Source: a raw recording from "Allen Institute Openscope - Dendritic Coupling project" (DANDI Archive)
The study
Awake head-fixed mice, free to run on a wheel, were habituated to Gabor-patch sequences and natural movies whose patterns were violated in later sessions. The collection was made to ask whether coupling between apical dendrites and cell bodies of pyramidal neurons depends on how well visual input matches predictions; competing theories differ on this.

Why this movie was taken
It is one excerpt of many recordings, not chosen for what it shows, and may be uneventful. Male mouse 634402 (Cux2-CreERT2;Camk2a-tTA;Ai93, 141 days old), lateromedial visual area. Layer 2/3 pyramidal neurons express GCaMP6f (brighter when calcium rises with activity). Two planes were imaged simultaneously by two-photon at 9.5 Hz: left, nominal 27 µm, aimed at apical dendrites (may include upper somata); right, nominal 168 µm, aimed at cell bodies. A bright cell can ghost at the same spot in the other panel. The clip covers 0 to 50.17 s (160 frames). Gabor sequences ('fixed' block: four 0.3 s images, then 0.3 s blank, every 1.5 s) run throughout; violating sequences at 7.9-10.6 s and 33.4-39.1 s. Recorded running speed is 0 throughout. Motion-corrected and denoised by the authors; three raw frames averaged per frame, so brief events are blurred; contrast fixed but separate per panel; gamma 0.7; scale not recorded; the picture may be rotated or mirrored.

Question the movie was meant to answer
Which structures in each plane change brightness, when, and is there any relation between the two planes or to the regular and violating sequences?

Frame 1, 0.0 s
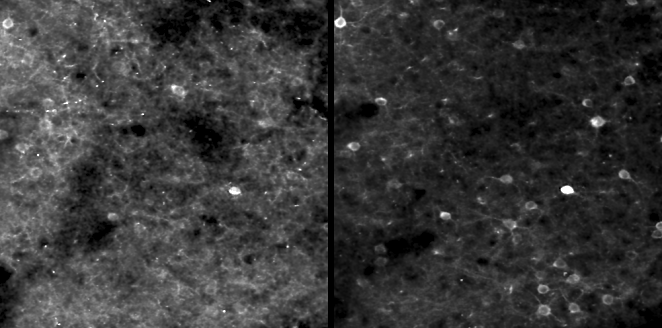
Layer 2/3 pyramidal neurons of a higher visual area are being sampled at two depths. In these cells, basal and perisomatic inputs, largely feedforward and local, drive the soma, while the apical tuft near the pia receives much of the feedback from other areas. Backpropagating spikes and dendritic calcium events can link the two compartments. The experiment asks whether that link changes when an expected Gabor sequence is violated.

In the deeper plane, scattered somata appear mostly as rings with dim centres, because GCaMP6f is largely kept out of the nucleus; some extend a proximal dendrite. The superficial plane is mainly a dense felt of fine processes with bright puncta, probably dendrites and perhaps some axons, plus a few upper somata. Dark gaps in both planes are probably blood vessels.

Most neurons sit near baseline calcium. One deep soma is filled and saturated, nucleus included: it may be firing strongly, but heavy indicator expression or poor health would look the same in one frame. The superficial spot at its matching position is probably its ghost, as is the one matching the bright cell near the corner, so neither shows dendritic coupling. The mouse is stationary, so running is not raising activity.

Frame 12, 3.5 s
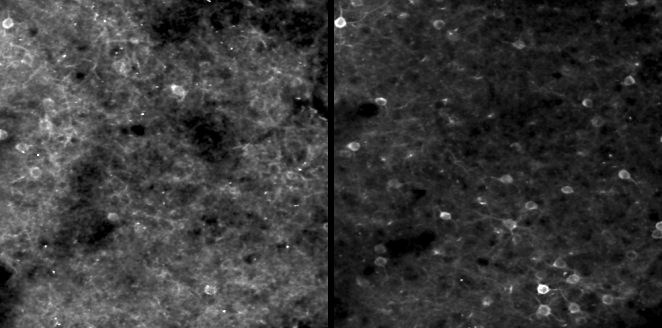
Individual layer 2/3 neurons are firing in brief, staggered bouts while most of their neighbours stay near baseline. The saturated deep soma falls by 0.9 s, brightens again at 1.6 s and is a ring with a dim nucleus by about 2.5 s. Two strong bursts followed by calcium clearance explain this better than poor health, my earlier alternative. A second deep soma is almost saturated at 0.3-0.6 s, then drops sharply by 1.3 s. A third, beside the large vessel, climbs in steps to a peak near 2.8 s, and one in the lower cluster flares at 3.5 s.

The superficial spots matching the first, second and last of these follow them at roughly a seventh of the deep change, as ghosts would. Two superficial groups have no active deep soma at their matches. A row of puncta is bright at 0 s and has mostly faded by 1.3 s. A few short, branched processes near it instead peak together at 0.9 s and fade by 1.6 s; a small deep body some way off peaks in the same frame, so these may be parts of one cell, or a coincidence.

All of this occurs during regular sequences, and no cell visibly repeats with the 1.5 s cycle.

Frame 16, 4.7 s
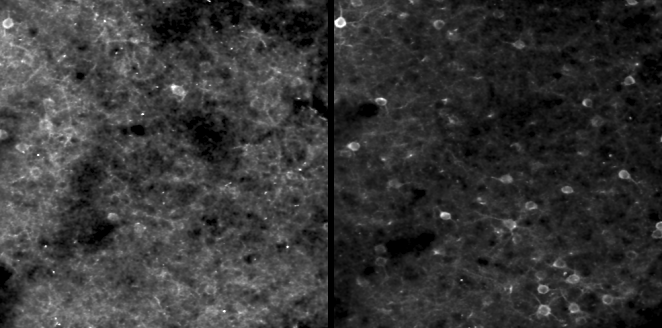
Layer 2/3 activity falls back toward baseline over this 1.2 s, with no clear new somatic flare in either plane. The lower-cluster neuron that flared at 3.5 s has lost most of its excess by 3.8 s and is an ordinary dim-centred ring by 4.1 s. That quick fall fits a short burst that stopped, after which pumps and buffers cleared the calcium, whereas the first saturated soma took longer because it fired a second burst. The superficial spot above the lower-cluster cell collapses in step, as a ghost would.

In the superficial plane, a diffuse patch nearer the top is brightest at 3.5 s and close to baseline by about 4.4 s. It has no bright partner below, so it is probably an upper soma or local neuropil. A ring-shaped soma near the left side dims too, but only about as much as the diffuse neuropil around it. That neuropil signal falls by a few percent in both planes between 4.1 and 4.7 s, which suggests a general easing of fine dendritic and axonal activity rather than this one cell's recovery.

Regular images continue over most of a cycle, yet no cell visibly responds to them.

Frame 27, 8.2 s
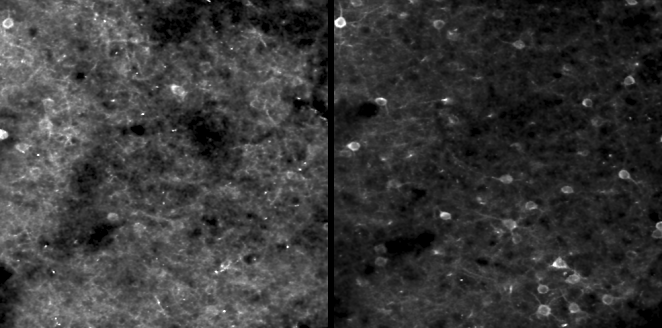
Layer 2/3 neurons resume brief, staggered firing, some of it spanning both planes, and activity continues as the first violating sequence starts (7.9 s). A deep soma that was barely visible fills at 5.4 s, nucleus and proximal process included, then is near baseline by 6.9 s, as after one short burst. Its superficial glow is probably a ghost. At 7.3 s, still during regular images, a soma toward the top right and one beside the vessel also flare.

More telling, a compact deep body at the lower edge rises at 7.3 s and peaks at 7.6 s. In the same frames a superficial lower-edge segment and a slanting, beaded strand light up well away from its matching spot. Ghosting cannot move a signal sideways, so these are probably branches of the cell below, reached by backpropagating spikes or firing with it, although no connection is traceable.

An upper soma at the left edge brightens stepwise from 6.3 s to 8.2 s, without a deep partner. By 8.2 s a triangular soma in the lower cluster flares, and a patch of its shape appears over the strand, probably its ghost laid on a process that was already active. One flare after violation onset could be coincidence, and the other rises came before it.

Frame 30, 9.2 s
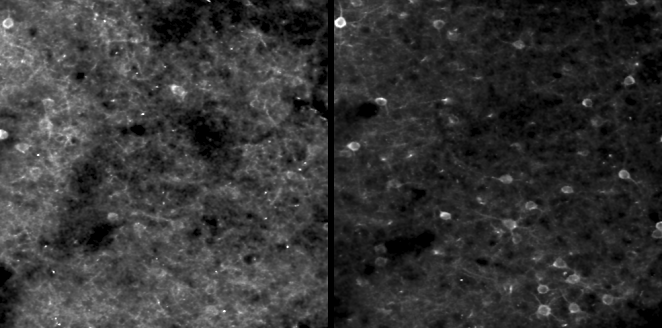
The lower-cluster neuron ends its burst while the violating sequences are still running, and two other cells fire and recover beside it. Its triangular soma stays filled through 8.5 s, has lost most of its excess calcium by 8.8 s and is a dim-centred ring by 9.2 s, the short-burst decay seen in earlier cells.

The bright patch at its matching superficial spot falls with it, as a ghost would. The slanting, beaded strand beneath that patch was active before this soma and declines with the compact deep body at the lower edge instead. It is therefore more likely a branch of that cell than of the triangular one.

A compact deep structure with a thin, beaded process flares at 8.5 s and has lost most of its excess by 9.2 s; a left-side deep soma also peaks at 8.5 s and is back by 8.8 s. Both have faint superficial matches, probably ghosts. The left-edge upper soma begins a slower decline. Between 8.8 and 9.2 s the diffuse neuropil signal drops by about 8% in both planes. No soma-wide response accompanies the violation, and one such dip cannot be tied to it.

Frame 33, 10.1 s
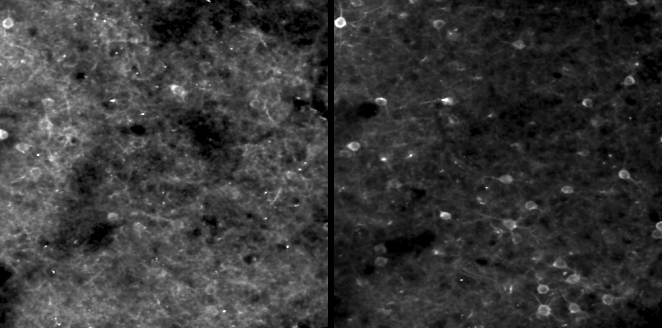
The compact deep structure that flared at 8.5 s fires a second burst, still within the violating period. It has dimmed but not quite reached rest at 9.5 s; by 9.8 s it fills again, with the same thin, beaded process leading from it, and it stays bright at 10.1 s. Repeated joint filling of body and process supports one neuron whose dendrite is invaded by spikes. Two separate puncta below it flare at 9.8 s and start to fade by 10.1 s. They stayed dark during the first burst, which weakens the idea that they are dendrites of the same cell; a coactive neighbour fits as well.

Superficial spots matching the body and one punctum rise in step, so they are probably ghosts. At the right side a slanting superficial process and a steeper one brighten slightly by 10.1 s, and a diffuse deep body near the right edge begins to rise in the same frame, away from their matching positions. These may be parts of one cell, but the change is small. The left-edge upper soma is brightening again.

Most somata do not change, so any violation response is limited to a few structures, and one coincidence cannot establish a link.

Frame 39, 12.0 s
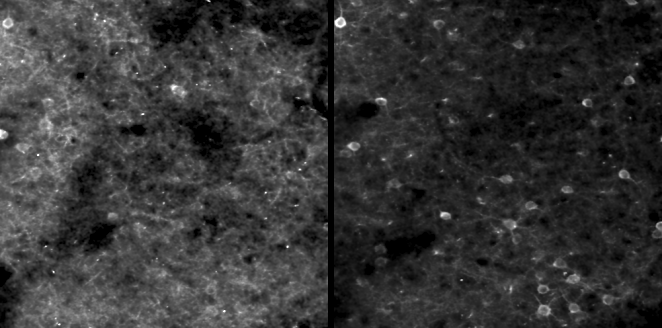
The active cells clear their calcium as the violating sequences end at about 10.6 s, and one other neuron then fires a brief burst during regular images. The compact deep body loses about half its excess by 10.4 s, holds near that level at 10.7 s and reaches baseline only by about 11.7 s, so a few more spikes probably followed its second burst. The bright punctum below it fades sooner, by about 10.7 s, a further hint that it belongs to another cell. The body's matching superficial spot dims with it, as a ghost would.

The slanting superficial process at the right peaks at 10.4 s and drops by 10.7 s, together with the diffuse deep body near the right edge. The left-edge upper soma brightens from 9.8 s to a second peak at 11.4 s before falling by 12.0 s, so it has fired a renewed bout with no deep partner.

A right-side deep soma is ordinary at 11.0 s, fills at 11.4 s, dims by 11.7 s and is near baseline at 12.0 s. Its superficial match follows, probably as a ghost. This burst comes about 0.8 s after violations stop, so strong firing does not require an ongoing violation, and most somata stay unchanged.

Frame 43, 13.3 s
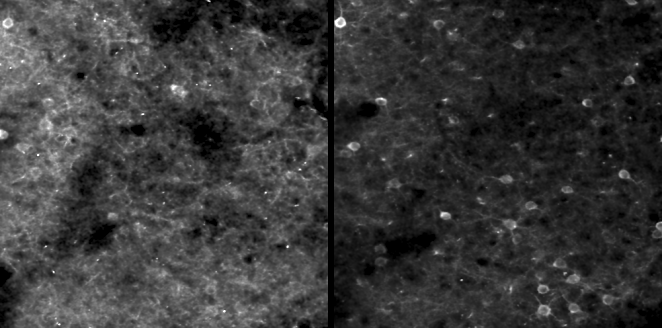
A single lower-cluster neuron fires a short burst during regular images, while most of its neighbours stay near baseline. Its ring-shaped soma is already brightening at 12.3 s, fills and peaks at 12.6 s, has lost much of the excess by 12.9 s and is an ordinary ring by 13.3 s. This rapid recovery fits a few spikes followed by calcium clearance. A faint ring at the matching superficial spot peaks with it and has the soma's shape, so it is probably a ghost rather than coupling.

In the superficial plane, two small puncta near the left side switch on separately, one faintly at 12.6 s and the other by about 12.9 s, and both are bright at 13.3 s. Neither has a bright deep partner. They are probably boutons or short dendritic segments with genuine local calcium, although the frames cannot say which.

The left-edge upper soma loses most of the excess from its 11.4 s peak by 12.9 s, then turns slightly upward at 13.3 s. This stop-and-start course suggests intermittent spiking rather than one slow clearance.

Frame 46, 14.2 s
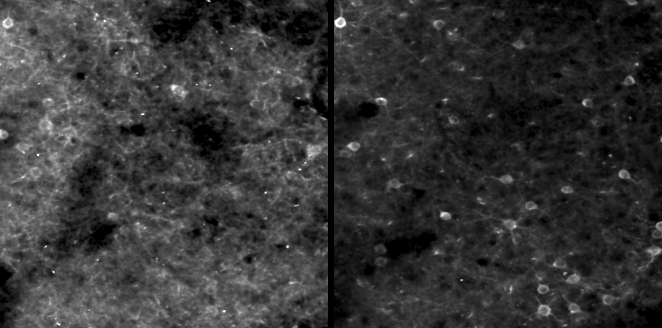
A deep neuron at the right edge and a superficial structure higher on the same side begin firing within the same 0.3 s, during regular images. Both are quiet at 13.6 s. By 13.9 s, calcium fills an irregular deep body and a branching, beaded dendrite below it, while another beaded process appears above. The body is brighter still at 14.2 s. This spread fits spikes invading one neuron's dendrites, although the upper process may belong to another cell.

In the superficial plane, a soma-like patch and a long, thin process leading to it brighten by 13.9 s and stay bright. The deep body does not lie at its matching position, so ghosting is unlikely. The shared onset could reflect two neurons receiving common input, or distant parts of one cell, but no connection is visible and chance remains possible.

The left-edge upper soma keeps dimming, and most other somata barely change.

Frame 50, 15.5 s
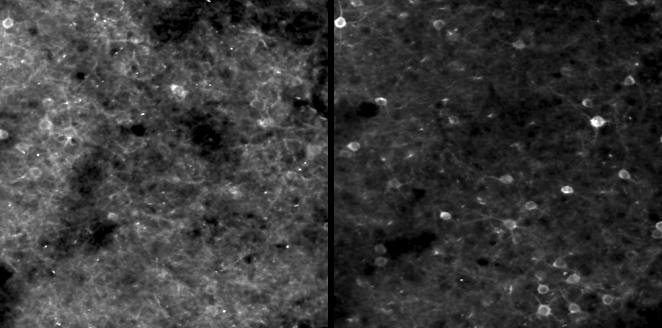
Several deep layer 2/3 neurons fire during regular images, while the pair that began at 13.9 s recovers. The right-edge deep body and its beaded dendrite fade together, about half gone by 14.8 s and near rest by 15.1 s, which fits a single neuron clearing calcium after a short burst. The superficial soma-like patch and long process also fade. Their similar time courses keep shared input or one cell possible, but ordinary indicator decay would make any two short bursts look alike.

A mid-right deep soma, ordinary at 14.5 s, fills by 14.8 s, peaks at 15.1 s and is falling by 15.5 s. A large soma in the lower cluster and a cell at the lower left edge rise more weakly over the same two frames. A neighbour of the first, toward the top, is only a faint ring until 15.1 s, then fills abruptly at 15.5 s with its proximal dendrites, probably as a strong burst invades them. Superficial spots matching the mid-right, large and top cells rise in step, so they are probably ghosts.

Three onsets at 14.8 s, with diffuse neuropil rising in both planes until 15.5 s, could reflect a brief shared drive. The other cycles so far show no such grouping, so it is not a routine image-locked volley.

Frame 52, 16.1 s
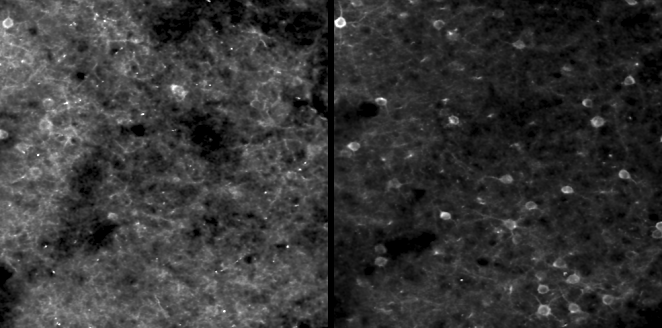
Firing passes to another deep neuron as the two from the last interval recover, again during regular images. The soma toward the top right stays filled, with its proximal dendrites, through 15.8 s, then is a dim-centred ring with barely visible dendrites at 16.1 s. This joint fall fits a short burst followed by calcium clearance, and its matching superficial spot fades with it, as a ghost would. The mid-right soma keeps declining more gradually. A soma farther left, faint through 15.8 s, brightens into a clear ring by 16.1 s; its still-dim nucleus suggests a weaker or just-starting burst.

In the superficial plane, the slanting, beaded process above the lower cluster is faintly visible by 16.1 s. The triangular soma nearest its matching position does not brighten, which favours genuine local calcium over ghosting. It is the same strand that was active from 7.3 to 8.5 s, so it can be active without that soma. A single punctum in the row near the left side is also bright again, with no deep soma at its match.

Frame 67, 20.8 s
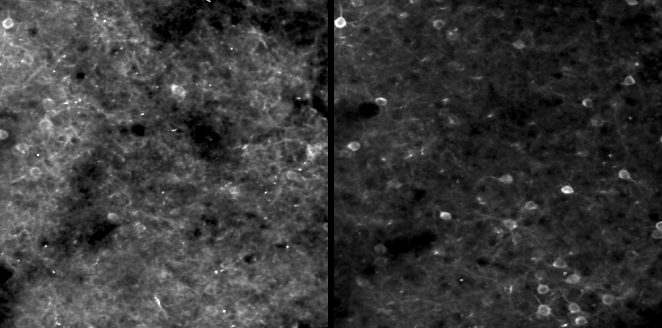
A group of superficial processes and a compact deep body at the lower edge now fire together, while other deep somata take brief turns, all during regular images. The deep body and the slanting beaded strand begin to rise at 16.4-16.7 s, and the superficial lower-edge segment follows abruptly at 17.0 s. All peak near 17.7 s, sink by 19.6 s and rise more weakly around 20.5 s. This repeats their shared 7.6 s bout. The segments lie away from the body's matching position, so ghosting cannot explain them, and one cell with several tuft branches is the simplest reading. The body is too small for a whole soma in focus, so it may be a trunk or a soma's edge.

The triangular lower-cluster soma fires at 19.2 s, when the strand is quiet, so it is not the parent. Other deep cells flare toward the top right (17.0 s), at mid-right (18.0 s) and in the lower cluster (19.9 s), the last with a probable ghost. A Y-shaped superficial process near the top right flashes at 18.6 s without a deep match.

By 20.8 s the superficial soma-like patch and its long process brighten together again, supporting one cell. Their 13.9 s deep companion shows no comparable flare, weakening that pairing.

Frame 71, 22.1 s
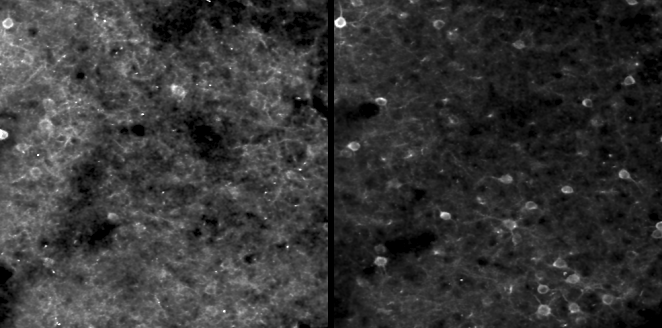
Activity changes hands again among layer 2/3 neurons, still during regular images. The mid-right deep soma, probably the cell that fired near 15 s, peaks at 21.1 s, falls sharply by 21.5 s and is an ordinary ring by 21.8 s, as after a short burst. Its superficial match brightens and fades with it, so it is probably a ghost. A deep soma beside the lower-left vessel then begins to fill at 22.1 s, and a faint spot at its match appears in step.

The left-edge upper soma brightens from 21.5 s and is very bright by 22.1 s, with no deep partner. Its stepwise rise suggests continued spiking, so this is another genuine bout after its earlier ones.

The superficial soma-like patch and its long process dim together by 21.5 s, further supporting one cell. The superficial lower-edge segment, the beaded strand and the compact deep body at the lower edge all lose most of their remaining excess by 21.1 s and reach baseline together by about 21.8 s. This shared decay again favours branches of one neuron over independent processes.

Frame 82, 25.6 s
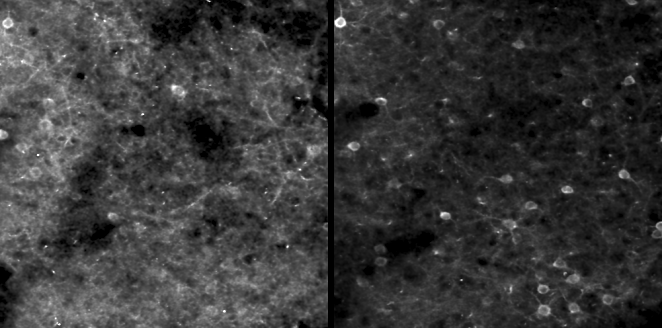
Layer 2/3 somata keep taking brief turns, while several superficial processes become active without deep somata at their matches. The soma beside the lower-left vessel peaks at 22.4 s and is an ordinary ring by 23.3-23.7 s; the triangular lower-cluster soma flares in the same 22.4 s frame. A mid-right soma fills at 24.0 s and falls at once; another lower-cluster soma flares at 24.3-24.6 s and recovers by 25.6 s. Its faint, ring-shaped superficial match follows it, as a ghost would.

In the superficial plane, the soma-like patch near the right edge jumps at 24.3 s, peaks at 24.6 s and flickers at 25.2 s before fading, so this upper cell probably keeps spiking. A nearby slanting process brightens gradually, as does a diffuse deep body near the right edge, very faintly. By 25.6 s two other long processes stand out. With no active somata at their matches, these are probably genuine dendritic or axonal signals.

The left-edge upper soma holds its peak until 23.0 s and loses more than half its excess by 24.0 s. This matches the speed of its earlier falls, so the longer bout reflects sustained spiking, not slower clearance. Regular images span more than two cycles without a common response.

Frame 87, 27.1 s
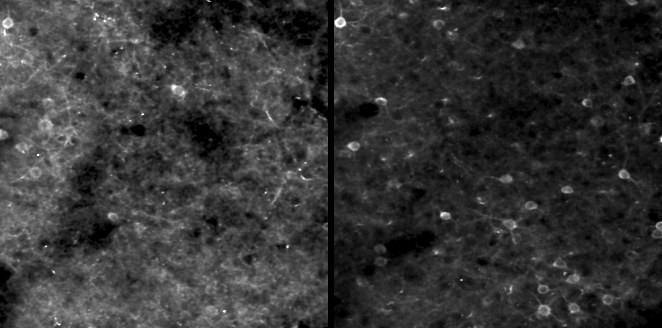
Several superficial processes on the right side now raise their calcium together, in step with a deep-plane body near the right edge. A slanting process, a short curved one beside it and a steep one above them strengthen from about 25.9-26.2 s, are strongest near 26.8 s and have dimmed by 27.1 s. A diffuse, soma-sized deep body with thin processes radiating from it brightens from 26.2 s, also peaks at 26.8 s and falls by 27.1 s. It lies away from the superficial processes' matching positions, and its own match barely changes, so ghosting is unlikely. The same structures rose slightly together near 10.1-10.4 s. Branches of one apical tuft above this cell are the simplest reading, with spikes and tuft calcium rising inside the same few hundred milliseconds; common input would look similar, and no junction is traceable. The frames are too slow to say which compartment leads.

A long process nearer the middle fades by about 26.2 s, as they rise, so it probably belongs to a different cell. The mid-right and lower-cluster somata keep clearing calcium. By 27.1 s a spot at the right edge and a short structure near the top brighten, too late to have driven the rise. The mouse sees only regular images, and no population-wide response appears.

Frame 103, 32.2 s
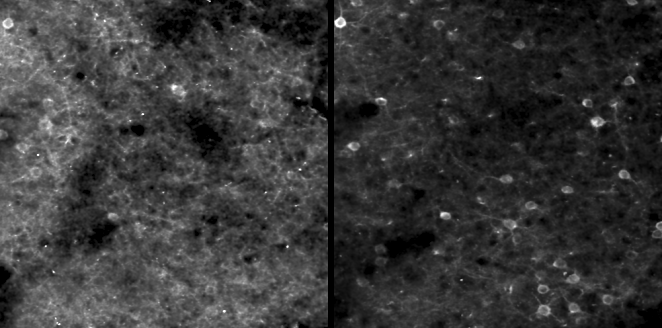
Single deep layer 2/3 neurons keep firing in turn during regular images, while the right-side superficial branches return to rest. A right-side soma with two thin processes flares at 27.8 s and has recovered by 28.4 s. A neighbour fills at 28.4-28.7 s and is back to a ring by 29.7 s. A third soma, a faint ring until then, fills at 30.6-30.9 s with short stubs of proximal dendrite, has nearly cleared by 31.6 s and fires a second burst at 32.2 s. Superficial spots matching all three appear with them, consistent with ghosts.

At 32.2 s a forked deep-plane process beside the third soma stands out, with a thin shaft running toward the first, now-quiet soma. It did not brighten when either soma fired earlier, so somatic bursts alone do not explain it. It may be a branch with its own calcium event, or another neuron's. In other layer 2/3 pyramidal cells, backpropagating spikes load calcium in some branches but not in their sisters (PMC8979587).

The superficial slanting and steep processes both reach baseline by about 29 s with closely similar time courses, which keeps the single-tuft reading. The left-edge upper soma also falls near baseline.

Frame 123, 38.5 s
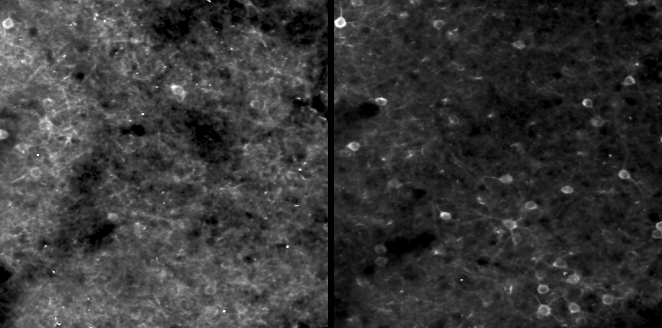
Most layer 2/3 neurons stay near baseline as the second violating period begins (33.4 s), but a few structures fire in both planes. A mid-right deep soma is an ordinary ring at 34.4 s, saturates by 35.3 s with a short proximal dendrite visible, falls by 36.3 s, brightens less strongly near 37.2 s and is a ring again at 38.5 s: a strong burst, partial calcium clearance, then a few more spikes. Its superficial match follows both bouts and is probably mainly ghost. It starts rising near 34 s while the soma is flat, however, so some real local calcium probably adds to it. A lower-cluster soma brightens weakly at 33.4 and 35.0 s.

Scattered superficial segments at centre-right flash at 35.0 s, and a different set of small forks and puncta on the right flashes together at 36.6 s. No deep somata fire at their matches, so these are probably real dendritic or axonal events. A deep cell at the top edge fires at 36.6-36.9 s, far from them. Such events cannot separate a violation response from spontaneous firing.

Before the violations, the third soma and, more slowly, the forked process fade. The forked process's shaft appears to meet the lower-right soma, though this could be an overlap. The left-edge upper soma brightens modestly again from about 36.6 s.

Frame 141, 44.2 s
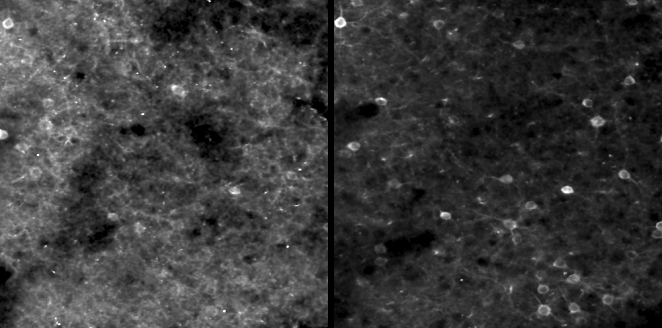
A scattered set of superficial segments becomes active together just after the second violating period ends (39.1 s). Short processes and puncta across the centre-right region brighten at 39.4 s, stay bright at 39.8 s and mostly fade by 40.7 s. The same segments flashed more weakly at 35.0 s, so they recur as a group. Fixed bright puncta nearby barely change, which argues against a focus shift, and no deep somata flare at their matches, so ghosting is unlikely. They may be pieces of one branching apical tuft cut by the plane, although shared input to several cells fits too. A lower-cluster soma fires at 39.4 s, but its stronger bursts at 3.5, 12.6 and 24.6 s left these segments quiet, so it is an unlikely parent. A small left-side deep body with a thin process also flares at 39.4 s. One coincidence near the violation's end cannot establish a response.

Large deep bursts are then absent until 43.5 s, when the mid-right soma saturates abruptly. It is already dimming at 44.2 s as another soma toward the upper right fills, both during regular images. The first has a clear superficial match, the second a fainter one so far, both probably ghosts. A few small structures flash near 41 s, and the left-edge upper soma stays moderately active.

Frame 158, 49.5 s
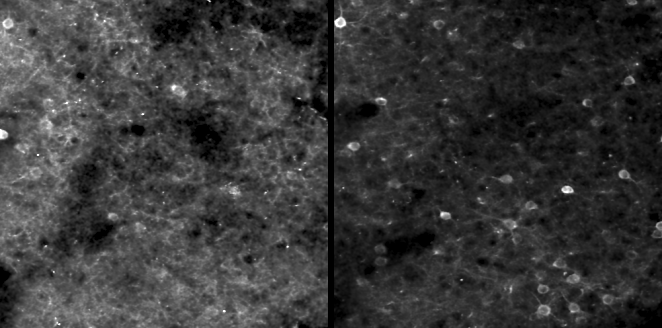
Deep layer 2/3 neurons return to isolated firing, while a row of superficial puncta becomes active without them, all during regular images. The mid-right soma has cleared most of its calcium by 45.1 s, stays an ordinary ring through 48.6 s, then fills again at 49.5 s. The upper-right soma peaks at 44.5 s and fades more gradually, nearly invisible by 46.4 s. Superficial matches of both follow in step, again as ghosts would.

In the superficial plane, a soma-like patch brightens from 44.5 s, peaks at 44.8 s and has mostly recovered by 46.1 s. No deep soma brightens at its match, so it is probably an upper soma or dendrites. At 47.0 s a left-side deep structure and a superficial punctum a short way from its match flash together, perhaps one cell's trunk and branch, though a single event could be chance. The row of puncta near the left side strengthens from about 47.6-48.3 s and is brightest at 49.5 s. Its beaded spacing suggests boutons along an axon, though separate dendritic segments remain possible.

The left-edge upper soma dips at 45.1 s, then climbs to a plateau at 46.4-47.6 s, consistent with renewed spiking. No common, image-locked response appears.

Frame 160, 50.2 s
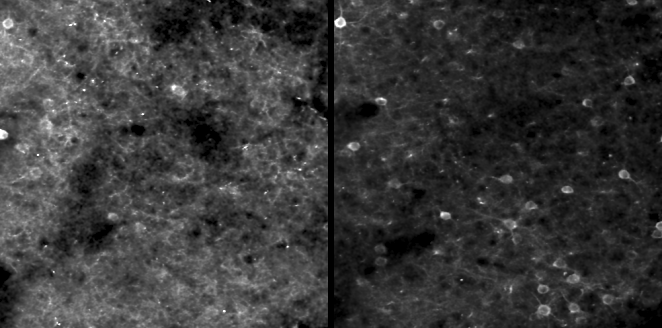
The mid-right deep neuron ends its latest burst as the clip closes during regular images. Its soma has already dimmed by 49.9 s and is a ring with a dim nucleus by 50.2 s, the same rapid calcium clearance seen after its earlier bouts. The superficial match fades with it, so it is again probably a ghost.

Superficial activity shifts independently. The row of puncta near the left side weakens together, which supports one axon or dendrite falling quiet, while several puncta and a short process above it brighten, probably parts of other neurites. The scattered centre-right segments that fired together at 35.0 and 39.4 s light up once more by 50.2 s, with no deep soma active at their matches. Their recurrence, now far from any violation, supports one branching tuft or a common input, and shows that they do not need a violation. A small deep-plane structure brightens too, but no connection is visible.

Across the clip, firing stayed sparse and staggered, and neither sequence type evoked a visible population-wide response. Two deep bodies rose repeatedly with superficial processes away from their ghost positions; these are the best candidates for coupled compartments, though no connection was traced.

